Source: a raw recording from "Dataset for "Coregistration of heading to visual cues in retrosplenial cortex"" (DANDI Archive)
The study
The authors image calcium activity in posterior dysgranular retrosplenial cortex of awake, head-fixed mice in a round, air-floated chamber with visual cues on its wall. They image local excitatory neurons, or axons from the anterodorsal thalamus or higher visual areas, to ask how this cortex aligns the sense of heading with visual landmarks.

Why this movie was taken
It is one of many recordings, not chosen for its content. Male mouse SKKS094 (Slc17a7-Cre) received AAV-Syn-GCaMP6s in the anterodorsal thalamic nucleus; brightening reports calcium rises in its axons. Stray labelled cell bodies or dendrites may show. A motor turns wall and floor around the mouse (first rotation block, lit according to the protocol). Heading starts at 55 degrees; full turns end at 21.6 and 40.6 s; cue positions were not recorded. Left: fluorescence, fixed contrast. Right: dF/F against each pixel's 25th percentile in this clip, -24.7% (black) to +396.7% (white), smoothed, dim pixels damped. 150 frames, 0.4 s apart, 0 to 59.6 s (timed at 10 raw frames/s; the file states about 20). Four raw frames are averaged per frame, from the first 600 of 7550. Central crop, 1.09 µm per pixel. Sideways motion is corrected; focus shifts remain and can change the whole field.

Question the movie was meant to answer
Does calcium activity in these axons vary with the mouse's heading relative to the chamber, and if so, where and when?

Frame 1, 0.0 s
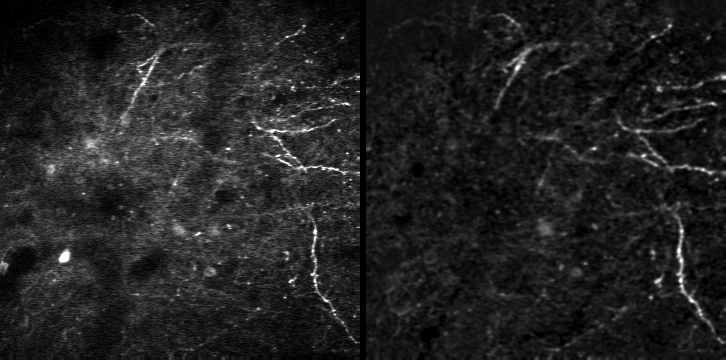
Axons from the anterodorsal thalamus carry the head-direction signal into retrosplenial cortex, branching among unlabelled neurons and vessels, which probably account for the dark gaps. Work elsewhere shows that each anterodorsal neuron fires most around one heading. A recurrent network maintains this code, vestibular and self-motion signals update it, and landmarks anchor it. Here the head is fixed while wall and floor turn, so the semicircular canals report no rotation. Visual cues, and perhaps stepping on the moving floor, must shift the code. Spikes open calcium channels in the axons and their boutons, and GCaMP6s reports the rise with a decay of a second or more.

At a heading of 55 degrees, one subset is already active. The long beaded process and the branched arbor above it stand well above their own low-activity level along their lengths, as does a shorter process across the field, while most of the neuropil is quiet. The shared rise along connected branches fits spikes invading a whole arbor, though the thicker segments could be stray dendrites. A compact body that is bright in raw fluorescence barely registers in dF/F, so its brightness is probably steady rather than a calcium event. Heading tuning would predict that these axons fall silent as the chamber turns and reactivate near 21.6 and 40.6 s.

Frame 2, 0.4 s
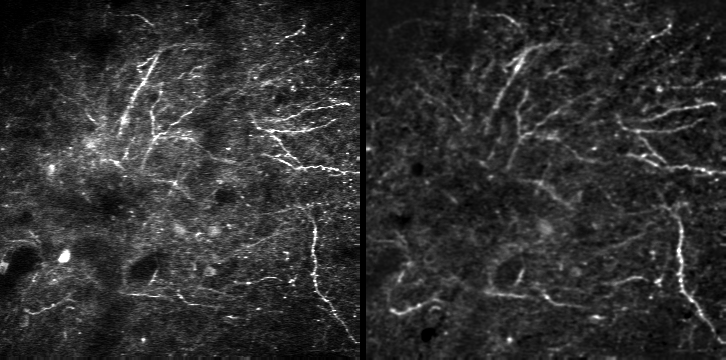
Most of this step is probably the imaging plane settling, with any new firing hidden inside it. Within 0.4 s, a forked process in the upper middle brightens along its branches, as do fibres beside the dark gap below it and a beaded axon near the compact body. Two other cell bodies brighten at once, by roughly 40 and 90%, a compact spot near the bottom appears, and vessel edges sharpen. Firing in scattered thalamic axons would not change all of these together, whereas an axial shift of a few micrometres makes fine axons and boutons look much brighter or dimmer [PMC7318612]. The fork was already faintly visible at 0.0 s. The long beaded process and the arbor above it keep their signal, so their axons have not fallen silent.

Heading is a weak explanation, since the chamber, turning at about 20 degrees per second, covers only about 8 degrees here. Synchronized thalamic firing or an arousal change could still have recruited some of these fibres. Calcium should fade over a second or more, whereas refocusing could hide them abruptly.

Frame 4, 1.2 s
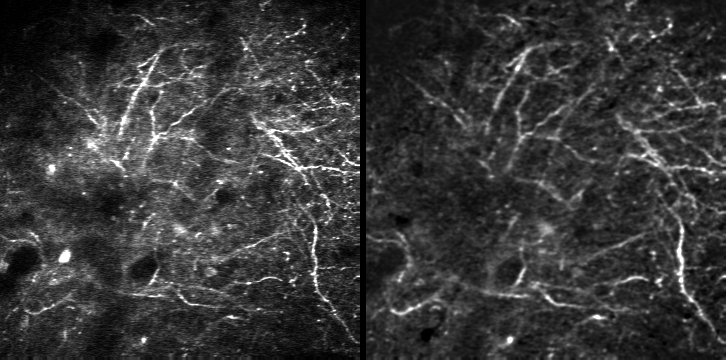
Another set of thalamic axons has started firing beside those already active. Little changes by 0.8 s, but by 1.2 s a dense strand of fibres brightens through the base of the right-hand arbor, down toward the long beaded process, and thinner branches appear above and beside it. Spikes invading one widely branched axon, or several firing together, would produce this near-simultaneous rise.

A focus shift fits this step less well, because the compact body and vessel-like gaps look nearly unchanged and the forked process stays in place. That fork has now lasted 0.8 s, compatible with slow GCaMP6s decay or continued firing.

The upper finger of the arbor dims while the beaded process stays bright, so the single shared arbor suggested at the start was probably several axons. The chamber has turned about 25 degrees since 0 s, so tuning could contribute, but synchronized bursting or arousal remains possible. Reactivation near 23 s, when this heading returns, would favour tuning.

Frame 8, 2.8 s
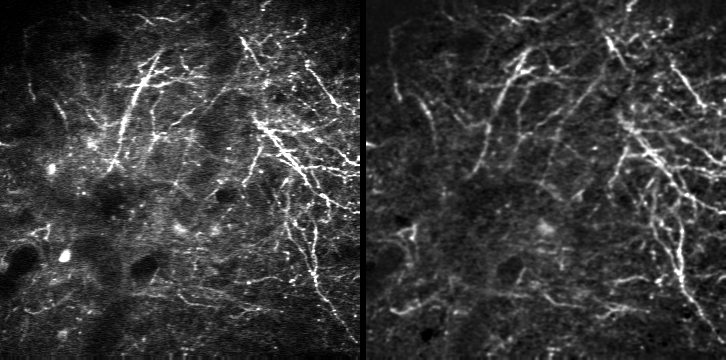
Activity now looks partly handed over between thalamic axons. By 1.6 s, a side branch has brightened below the right-hand arbor, while two thin fibres at the far left emerge and strengthen by 2.0 s. The arbor's trunk stays high throughout, and at 2.8 s parallel branches beside the beaded process and two straight segments above brighten sharply. Meanwhile the fibres beside the lower dark gap lose about half their signal, mostly after 2.0 s, and the forked process begins to dim, a pace that fits GCaMP6s decay after firing slows.

The chamber slows and adds only about 17 degrees here, so tuned axons could exchange at the edges of their preferred ranges, but heading alone explains the swap less easily. Mixed gains and losses also argue against a single arousal-driven rise. Focus drift is a serious rival: a compact spot near the bottom fades, a cell body below the left-hand gaps brightens nearly threefold, and fibres around those gaps change shape. Some apparent recruitment may therefore be fibres entering the imaging plane.

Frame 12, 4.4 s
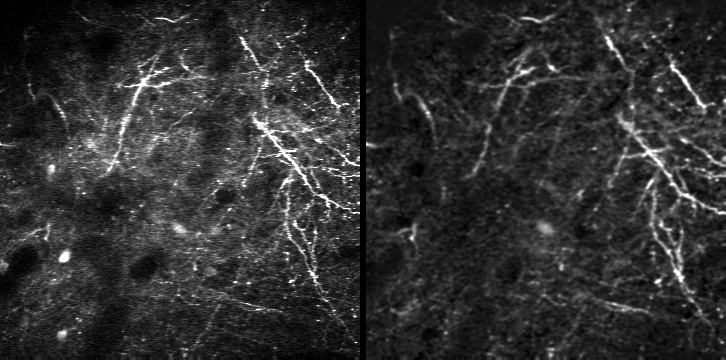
Many thalamic axons are now quieting while a smaller set keeps firing. The thin diagonal fibres across the middle of the field fade stepwise from 2.8 to 4.4 s, and the side branch below the right-hand trunk weakens, as does a fibre at the lower left. This gradual loss fits GCaMP6s decay after spiking slows.

The right-hand trunk, its main lower branches and two straight segments above them stay high. Their calcium has been elevated too long for a single early burst to explain easily, so these axons are probably still firing. The chamber has almost stalled, adding only about 12 degrees here and 54 since the start. Sustained firing is therefore what the broad tuning known in anterodorsal neurons would predict, but not proof of it, and the fading of the others owes little to a change of heading.

The last step looks partly optical: by 4.4 s a crossing fibre in the upper-left arbor sharpens as its upper finger dims, and a thin link below one straight segment becomes clearer, suggesting refocusing rather than new firing.

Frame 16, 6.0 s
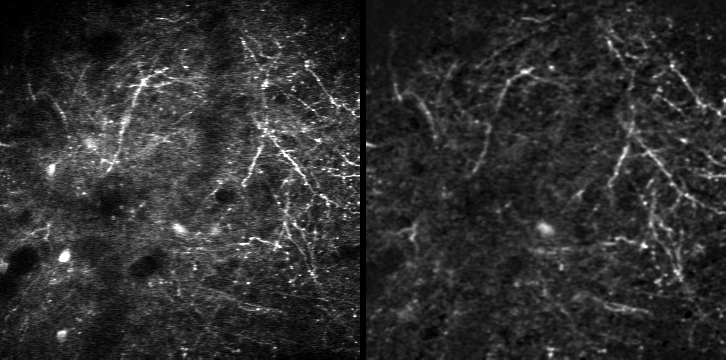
The thalamic axons that sustained the strongest activity are now quieting as a smaller group becomes active. The right-hand trunk, its beaded lower branches and the straight segments above lose signal gradually, mostly after 4.8 s, while largely keeping their outlines. That pace fits GCaMP6s decay once spiking slows. Meanwhile, a short varicose fibre beside the lower branches appears by 5.2 s and strengthens by 5.6 s, and a side branch near the top of the trunk brightens as the trunk fades. Since spikes normally invade a whole arbor, that branch probably belongs to a different axon.

The chamber has picked up speed, adding about 30 degrees here and about 85 since the start, so this is the exchange expected if the fading axons prefer earlier headings. Focus drift could still contribute: the trunk's blurred upper end thins, and a beaded fibre near the straight segments sharpens. The trunk was strongest at headings of about 85 to 125 degrees, so its recovery near 23 to 25 s is the key test.

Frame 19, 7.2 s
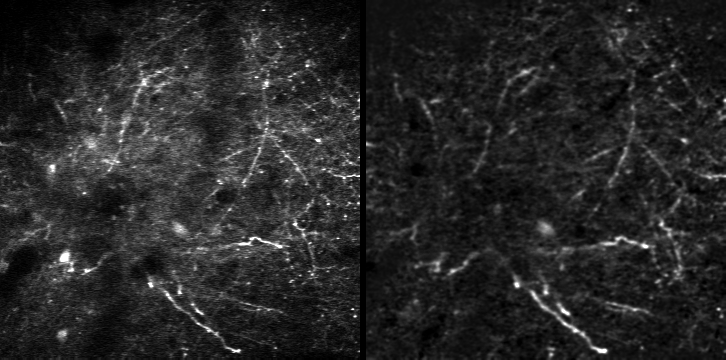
A new set of axons has probably started firing as the trunk's group keeps quieting. By 6.4 s two neighbouring diagonal fibres light up beside the lower dark gap. They strengthen by 6.8 s and stay bright, while a curved fibre on the gap's other side follows, peaking near 6.8 s. All may belong to one axon passing the gap, though their thickness leaves stray dendrites possible. The kinked horizontal fibre also intensifies, while the trunk's right lower branch and the far-right diagonal fibres fade gradually.

A burst could recruit these fibres this quickly, but refocusing could too: the lower gap shrinks as they appear, and the arbor's upper fingers blur. The nearby paired fibres barely change, so any refocusing was not uniform in its effects.

The chamber nearly stalls again, turning only about 6 degrees, from 140 to 146. A change this abrupt therefore owes little to a change of heading within the interval, unless these axons' preferred range began here or the internal code lags the cues. Tuning predicts their return near 26 s.

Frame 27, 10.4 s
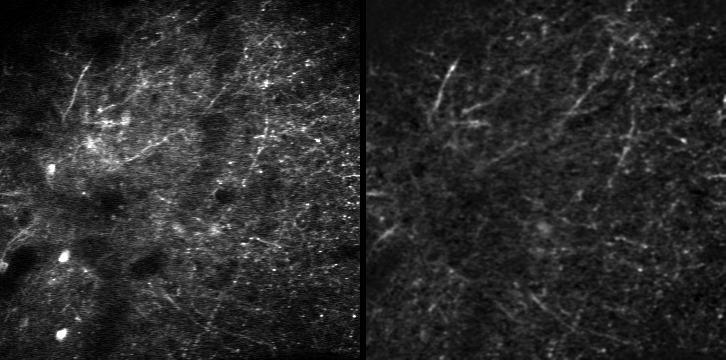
The axons recruited near 6.4 s are falling quiet, and a sparser set is taking over. The diagonal fibres beside the lower dark gap and the kinked horizontal fibre stay bright at 7.6 s, then fade stepwise to near baseline by 10.4 s, keeping their outlines through most of the decline. GCaMP6s decay after spiking slows would look like this. Meanwhile a long straight fibre descending toward the centre from the upper right appears abruptly at 9.2 s and is already fading by 10.4 s, when a short straight segment and a crossing fibre emerge in the upper left.

A steady turn would add about 61 degrees here, enough to carry heading across much of one anterodorsal tuning curve. However, the compact spot near the bottom brightens in raw fluorescence by 8.4 s, just as many fibres dim together, so refocusing probably deepened that step and may have exposed the newcomers. Tuning predicts the straight fibre's return near 28.2 s and the upper-left segment's near 29.4 s.

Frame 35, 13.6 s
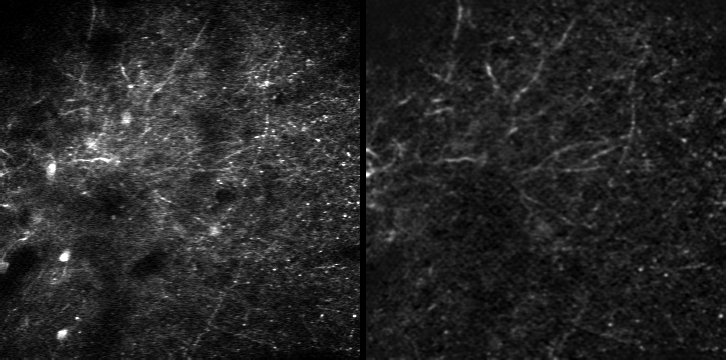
The active set of thalamic axons keeps changing, in short episodes and without a field-wide rise. The upper-left straight segment and its crossing fibre weaken at 10.8 s and are largely replaced by a differently shaped fork by 11.6 s. A straight horizontal fibre near the centre and fine branches at the lower right are then prominent. The horizontal fibre fades over about 0.8 s, while fibres at the left edge persist to 13.6 s, probably because their axons keep firing.

A steady turn would add about 61 degrees here, so successive heading preferences could produce this sequence. The last step is less convincing: within 0.4 s, a vertical fibre, two converging fibres and a wavy horizontal one appear together in the upper half, mostly unconnected. Synchronized bursting could do this, but the compact bodies look unchanged and nearby strands change shape, so a small focus shift exposing already active axons is at least as likely. Tuning predicts the central horizontal fibre's return near 30.6 s and the latest group's near 32.6 s.

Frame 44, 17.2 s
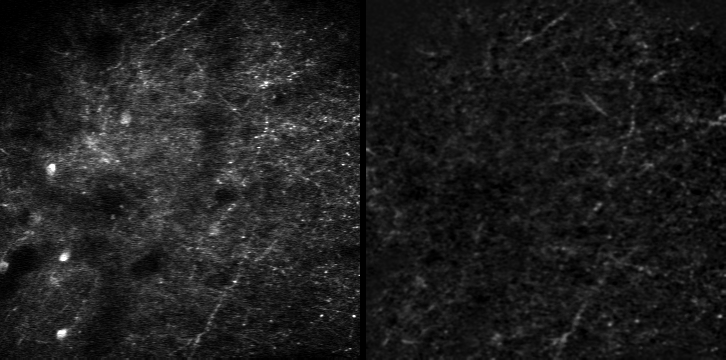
Another brief group of thalamic axons has probably fired and fallen quiet, leaving little strong activity. By 14.4 s a curved fibre right of centre and a forked process near the middle light up, and a short segment appears at the lower right. The curved fibre and fork then dim stepwise through 16.0 s with their main branches recognizable, as GCaMP6s would after spiking slows. The long diagonal fibre at the bottom instead strengthens by 15.2 s and remains at 17.2 s, so its axon probably keeps firing.

A steady turn would add about 68 degrees here, enough for such an exchange, but refocusing still confounds it. The two converging fibres seen at 13.6 s largely vanish by 14.4 s as the wavy fibre gains a hooked end, and the fork changes shape before most remaining segments disappear together by 16.8 s. Tuning predicts the curved fibre's return near 33.4 s and the diagonal's near 34 to 36 s.

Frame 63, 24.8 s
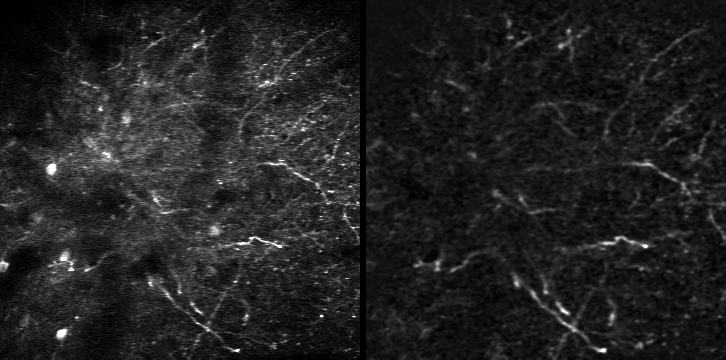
The thalamic axons active near 6.4–7.6 s have probably fired again about one turn later. From 24.4 s, the paired diagonal fibres beside the lower dark gap, the curved fibre on its other side and the kinked horizontal fibre brighten together along their earlier paths. Heading is then about 110 to 120 degrees, some 25 degrees short of where the diagonals first appeared, close enough for broad tuning. That is the best evidence so far, but one recurrence is not proof. The gap shrinks again, so focus may contribute. The old plane is not simply restored, however: a central cell body that was bright in the first episode is missing.

The trunk's group shows no recovery through 24.8 s, most of its expected window. The missing body means that tissue seen in the first seconds has drifted out of the plane, so this absence says little about tuning.

Branches around the left dark gaps and short upright fibres below them flare at 18.4 and 22.0 s, just as the curved fibre right of centre weakens; it returns at 18.8–20.0, 22.4 and 24.4 s. Such alternation is too quick for heading or GCaMP6s decay and points to refocusing, weakening the 33.4 s test. The lower diagonal persists through 21.6 s, then weakens.

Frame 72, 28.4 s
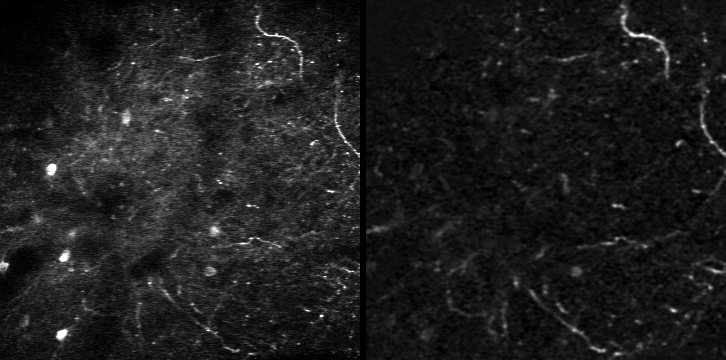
The thalamic axons expected near 26 s complete a second episode, then hand over to others. The paired diagonals beside the lower dark gap peak at 26.4 s, at a heading near 148 degrees, within about 5 degrees of their first peak. They and the kinked horizontal fibre then dim along the same paths, to less than half by 28.4 s, much as they did the first time and as GCaMP6s would after spiking slows. This match strengthens the case for heading tuning, though a floor-locked focus shift remains possible. The curved fibre right of centre instead fades by 26.0 s while this group persists, so no field-wide change explains both.

By 27.2 s, branches around the left dark gaps flare and soon fade. The same branches flared at 18.4 and 22.0 s, at headings more than 90 degrees away, so they do not prefer this heading alone. A curved, beaded axon at the upper right emerges then and brightens through 28.0 s without changing shape, fitting increased firing in its boutons. The straight fibre predicted for about 28 s is not evident, which counts against simple tuning there. A round cell body becomes clearer, so refocusing may contribute.

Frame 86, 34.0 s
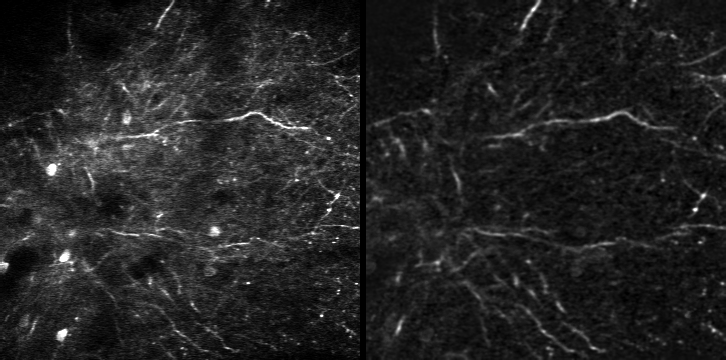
Thalamic activity drops, then returns in another set of axons, probably partly because focus shifts. The curved upper-right axon fades along its path by 29.2 s as hooked branches beside the lower-left gap flare. By 30.4 s the axon is nearly lost and the branches have blurred, while two compact bodies brighten in raw fluorescence, so a changed plane probably contributes to the lull through 31.2 s.

By 32.0 s two converging fibres flare at the right and dim with recognizable outlines by 33.2 s, as GCaMP6s would. They follow different paths from the pair seen at 13.6 s, so they are new axons rather than a recurrence. The paired diagonals beside the lower dark gap, with their curved and kinked companions, reappear at about half strength at 32.4 s. Heading is then near 260 degrees, over 100 degrees from their last peak, which weakens tuning, although the gap shrinks again and refocusing may have exposed leftover signal. By 34.0 s a different wavy horizontal fibre and a vertical fibre appear as one compact body dims. A branched, varicose fibre at the right stays bright from 32.0 s.

The fibres predicted for 29.4, 30.6, 32.6 and 33.4 s are not evident, weakening tuning there unless they left focus.

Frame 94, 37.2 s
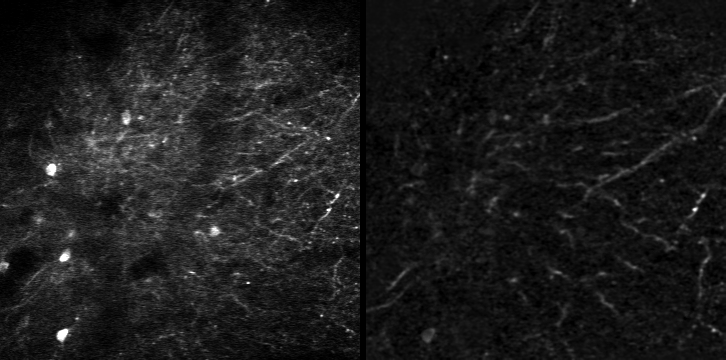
Thalamic activity passes from the lower axons to a sparser set on the right. At 34.4 s a small fork flares near the centre while the paired diagonals beside the lower dark gap brighten again with other lower fibres. These fade along their paths by 35.2–36.0 s, as GCaMP6s would after spiking slows. The wavy horizontal axon dims too, then rebrightens by 36.0 s beside a parallel strand before fading again, so renewed firing or a focus shift may prolong it. By 36.8 s a long straight axon descends from the right edge and strengthens, with short branches below it by 37.2 s.

The chamber turns about 60 degrees, enough for such a handover. The small fork was active at 14.0–16.0 s, a turn earlier at similar headings, but it also flickered on between 17.6 and 25.6 s, so its return is not specific. The diagonals have now been active near 300 degrees as well as 150, which fits single-peaked tuning poorly. The lower diagonal expected between 34 and 36 s runs a different way and is not evident. The bottom compact body gains a rim in dF/F by 36.0 s, so focus probably contributes. The straight axon's course differs from that of the fibre at 9.2 s, so it is new; tuning predicts its return near 56 s.

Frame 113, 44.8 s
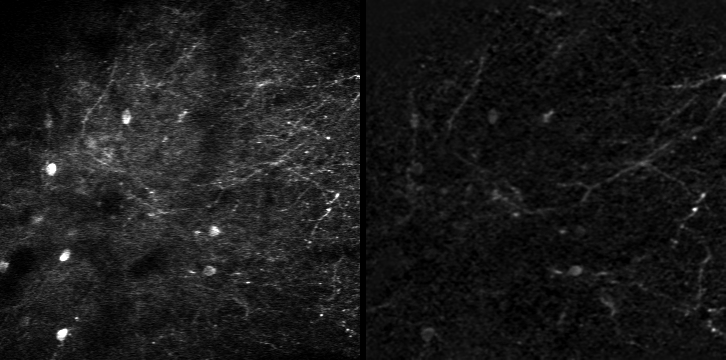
Thalamic activity passes through two more short episodes that fit heading tuning poorly. By 38.4 s, an upper-left group (near-vertical fibres and a bent axon beside a compact body) flares alongside fibres below and to the right. By 39.6 s the others are mostly lost while this group stays bright, then fades along its paths by 40.8 s, as GCaMP6s would after spiking slows. A compact body near the centre brightens by 40.8 s, so defocus probably deepens that lull. Different fibres fill the field by 42.4 s and have largely dimmed by 43.6 s.

The trunk's group shows no recovery between 42 and 44 s, when its headings return. The paired diagonals, my best case for tuning, are also not evident at 43.6 to 44.8 s, as their headings return. Meanwhile, an axon at the right partly retraces the straight axon of 37.2 s, after only about 145 degrees and so too early for one turn. However, a cell body below centre, faint at 40.8 s, now stands out, and the central body seen in the first seconds is still missing, so a changed plane could hide the trunk and the diagonals and expose this axon.

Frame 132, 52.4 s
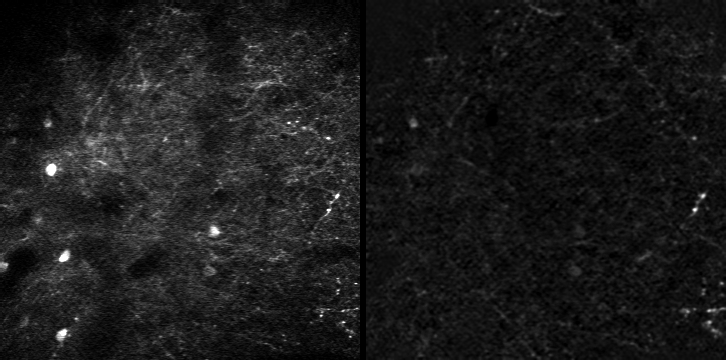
Most thalamic axons fall quiet by 52.4 s, after an alternation too quick for heading tuning alone. Branches around the left dark gaps flare at 45.2–45.6 s and are lost by 47.2 s. They retrace the branches of 27.2 s at nearly the same heading, but those branches also flared at 18.4, 22.0 and 29.2–30.8 s, so this match is not specific. The bent upper-left axon is present at 44.8, 47.2 and 50.0 s but lost at 46.0 and 48.8 s. Unconnected fibres return with it at 50.0 s, so focus is probably oscillating.

That moment restores the 44.8 s plane only in part, because an upper-left cell body has lost about half its brightness, so the missing long right-hand axon may have fired less or left focus. Boutons at the lower right stay bright through about 145 degrees of turning, so sustained firing or raised calcium there looks weakly tied to heading. Those further up on the right dip by about half near 48 s and recover by 50 s, as oscillating focus could make them do.

The converging fibres of 32.0 s, due near 51 s, are not evident, weakening tuning for them unless they left focus.

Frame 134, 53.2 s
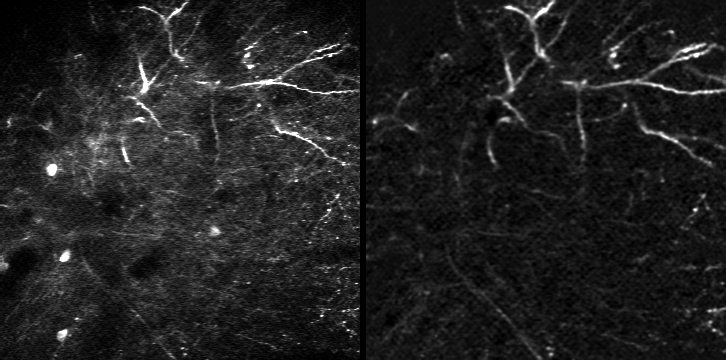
A large set of thalamic processes has probably begun firing, in fibres that have been silent or out of view until now. By 52.8 s a forked horizontal fibre, its descending vertical branch and forks toward the upper left appear almost at once. By 53.2 s they have strengthened along the same paths, as expected if GCaMP6s is still following a burst, though the thickest segments could be stray dendrites.

The heading is near 290 degrees, last passed around 34 s. None of these processes was evident then: the wavy horizontal fibre of 34.0 s ran along a different path. Heading alone therefore does not explain this burst, unless the processes were out of focus on the earlier pass. Faint diagonal and horizontal fibres in the lower half do partly retrace those of 34.4 s, about one turn earlier, and are weak support for tuning.

Focus remains a serious rival. A small body at the left and the cell body below centre dim by 53.2 s, and the right-hand boutons dim, so a plane change could expose already bright fibres.

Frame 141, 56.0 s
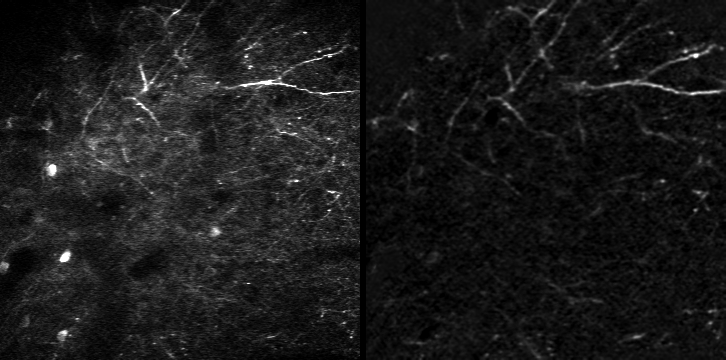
The synchronized group of thalamic processes has probably stopped firing, and its calcium is clearing. The forked horizontal fibre, vertical branch, upper-left forks and right diagonal peak at 53.6 s and mostly stay high through 54.4 s, then fade along unchanged paths by 56.0 s. A decline over about 1.6 s fits GCaMP6s after a burst better than abrupt loss of focus, supporting real activity in this group. The plane is also drifting, since a cell body near the bottom loses about a third of its brightness over the same period.

The vertical branch and right diagonal fall to about a quarter of their peak by 56.0 s, whereas the horizontal fork keeps more than half. The fork may still be firing, or thinner branches may clear calcium faster; the vertical branch may also belong to another cell that only crosses it.

The lower diagonals disappear by 54.0 s while this group stays high, so the two are not one unit. Faint new fibres near the centre and upper left appear late, as the lower dark gap sharpens, so refocusing may expose them. The long straight axon of 37.2 s is not evident at about 56 s, when its heading returns, which weakens tuning for it.

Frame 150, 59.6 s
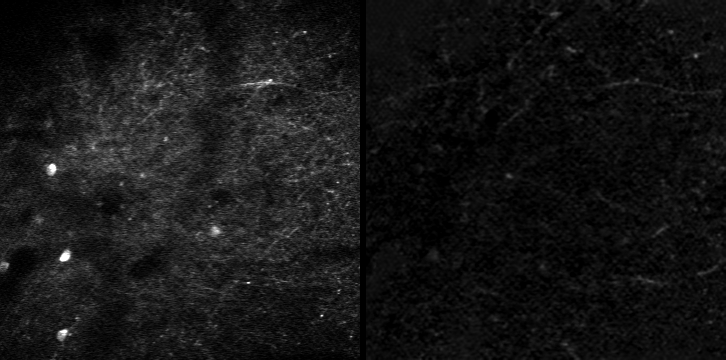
The thalamic processes that fired together near 53 s are now probably almost silent as their remaining calcium clears. The upper-left forks weaken by 56.8 s and are nearly gone by 58.4 s. The horizontal fork dims steadily along an unchanged path, leaving a faint line at 59.6 s. This smooth decline fits GCaMP6s decay after spiking slows, so the fork need not have kept firing long past 56 s; its thicker processes, possibly stray dendrites, may simply clear calcium more slowly.

Focus still contributes: the faint central fibres vanish by 56.8 s, and a small body at the left brightens through 57.6 s, then fades. A diagonal fibre near the centre at 59.2 s is too weak and late to interpret.

The third turn is only just ending, and the headings at which the trunk's group was strongest lie a second or two ahead, so this pass cannot test its return. Overall, these axons show real, shifting activity with one good one-turn recurrence and few others, and this minute does not establish heading tuning.

